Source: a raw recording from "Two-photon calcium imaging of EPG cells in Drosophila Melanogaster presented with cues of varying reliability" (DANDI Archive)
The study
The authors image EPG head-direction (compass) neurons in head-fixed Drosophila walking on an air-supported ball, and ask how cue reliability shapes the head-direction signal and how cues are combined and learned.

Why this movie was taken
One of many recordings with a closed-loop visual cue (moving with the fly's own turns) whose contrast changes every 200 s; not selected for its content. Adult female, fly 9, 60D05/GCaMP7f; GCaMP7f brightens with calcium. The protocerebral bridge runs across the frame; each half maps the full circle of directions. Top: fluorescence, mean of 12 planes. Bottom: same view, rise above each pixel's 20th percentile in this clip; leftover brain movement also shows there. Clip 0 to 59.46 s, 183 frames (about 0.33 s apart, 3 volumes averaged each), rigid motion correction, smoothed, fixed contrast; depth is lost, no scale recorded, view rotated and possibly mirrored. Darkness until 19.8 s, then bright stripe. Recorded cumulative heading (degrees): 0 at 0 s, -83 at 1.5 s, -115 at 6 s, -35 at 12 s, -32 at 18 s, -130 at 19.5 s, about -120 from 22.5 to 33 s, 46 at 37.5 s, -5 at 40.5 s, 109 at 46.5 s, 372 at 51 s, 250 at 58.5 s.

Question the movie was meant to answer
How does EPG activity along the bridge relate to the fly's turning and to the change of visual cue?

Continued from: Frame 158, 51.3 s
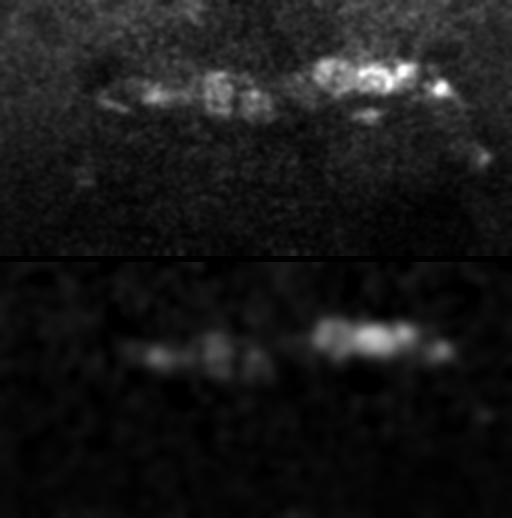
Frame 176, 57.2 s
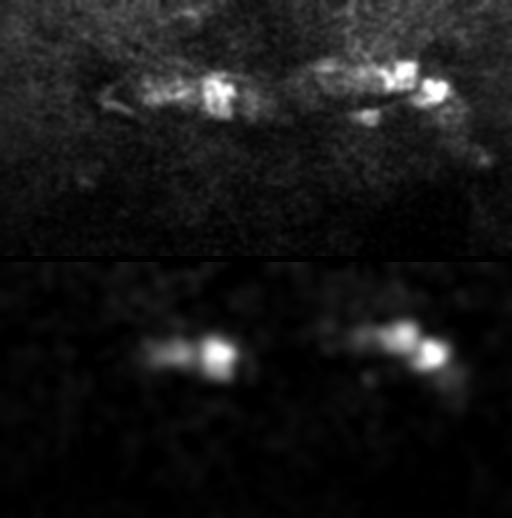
The compass overshoots slightly, wavers around its heading after the full circle, then makes a fast negative turn. By 51.9 s the weak activity at the bend of the lateral arm and at the outer member of the midline pair has gone, so much of the breadth at 51.3 s was probably a GCaMP trail. At 51.6 to 51.9 s the peak's midline-side neighbour matches it, as expected shortly after heading reaches 372 degrees. The EPG bump then leans outward at 52.9 s, as recorded heading falls to 340 degrees at 52.5 s, inward again by 55.2 s, and outward by 56.2 s. Heading is 332 and 342 degrees at 54 and 55.5 s, so these shifts of about half a glomerulus may partly follow small turns, with noise in the estimate adding to them.

By 57.2 s the peak has passed to the bend, leaving the inner glomeruli dim, while the other half brightens strongly nearer the midline. Both halves agree on one to two glomeruli, and recorded heading is 265 degrees at 57 s (equivalent to -95); nearly the same pattern appeared early in darkness near -83 degrees. PEN input and the stripe could each drive this.

The imbalance narrows again at this position, supporting unequal glomeruli, though turn drive may add. If the offset holds, activity should move on toward the midline pair and the arm's tip.

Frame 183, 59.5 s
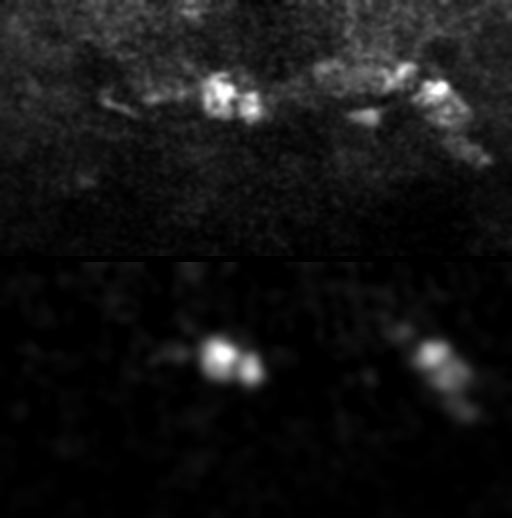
The compass completes the predicted move as the fly nears 250 degrees (equivalent to -110). Until 58.2 s the EPG bump pauses and dims slightly. By 58.8 s the inner member of the midline pair lights up in one half while activity extends past the bend of the lateral arm in the other. By 59.1 s the midline pair is clearly active and the glomerulus inward of the bend has nearly emptied, so both halves agree on a further negative turn of up to one glomerulus. The bend still leads its arm at 59.5 s, so the move may be unfinished.

Headings near -115 degrees in darkness and now with the stripe therefore recruit roughly the same glomeruli, after more than a full circle. The stripe has not visibly remapped the compass, though its agreement with self-motion leaves its contribution unresolved.

The midline pair now outshines the lateral arm, again favouring unequal glomeruli. The nearby spot persists as the inner glomeruli empty, so it is probably not their neurite.

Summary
The fly's compass keeps one heading estimate as matched bumps of EPG activity in the two half-bridges. Turning hands activity to neighbouring glomeruli, in the same direction along both halves. From other work, PEN neurons excited by turns drive this shift (PMC5440168), recurrent excitation and broad inhibition sustain the bump, and ring neurons tie it to vision through plastic inhibitory synapses (PMC12724720).

In darkness the bump followed a negative turn (0 to 5.9 s), reversed (6.9 to 9.5 s), held while its strength varied, with one small excursion at 16.0 to 16.7 s, then moved fast just before the stripe (18.9 to 19.3 s). It did not visibly jump at stripe onset. It faded to about a third of its strength by 28 to 32 s while heading was steady, without leaving its glomeruli, and recovered from 33.0 s. Large turns then swept it back (35.3 to 38.2 s), reversed it (40.5 and 41.8 s), wrapped it around the circle (47.7 to 51.3 s) and returned it toward its -115 degree position (57.2 to 59.5 s).

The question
The movie answers this partly. The relation to turning is clear: EPG activity shifts with the sign and roughly the size of recorded turns, without a landmark (0 to 9.5 s, 18.9 to 19.3 s) and with one, trailing heading by about 0.6 s. Similar headings recruit similar glomeruli at 0.0 and 51.3 s, and at 5.9, 19.3 and 59.5 s. The offset is thus preserved to within about one glomerulus for most of the clip, across the cue change and a full circle, apart from a larger lag in the fastest turn near 51 s. Strength follows turning: it tends to be higher in faster turning (rank correlation about 0.65) and falls when heading is flat (13 to 15 s, 22 to 32 s, 44 to 46 s). It can also change without net turning (33.0 s), and the link was weaker in clips from four other flies.

The role of the cue stays unresolved. No reset or lasting strengthening follows 19.8 s, but the fly had just turned and then held its heading, and afterwards stripe and self-motion agreed. Only one cue change was seen.

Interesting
1. The bump fades to a weak, localized remnant (28 to 32 s) and strengthens in the same glomeruli (33.0 s) before net turning. Weak EPG activity probably holds the heading, though the stripe may help. The fade and remnant are fairly sure, the cause unsure. A clip from another fly also shows a bump fading and recovering at nearly constant heading. Test: compare pauses in darkness and with the stripe, tracking walking speed.

2. The imbalance between halves depends on position: large at 0.0 and 37.2 s, small at 19.3 and 59.5 s. Unequal expression, cell number or depth probably explains it, with moderate confidence; turn drive may add. Test: map amplitudes over full turns both ways, with a calcium-insensitive marker and depth-resolved imaging.

3. The halves briefly disagree at 36.3 to 36.9 s, with a weak, broad bump. This may be a short pause in the turn, fast rotation blurred by averaging and GCaMP decay, or real loss of coherence; confidence is low because heading is sampled every 1.5 s and focus may have shifted. Test: image faster during imposed cue jumps and spontaneous fast turns.

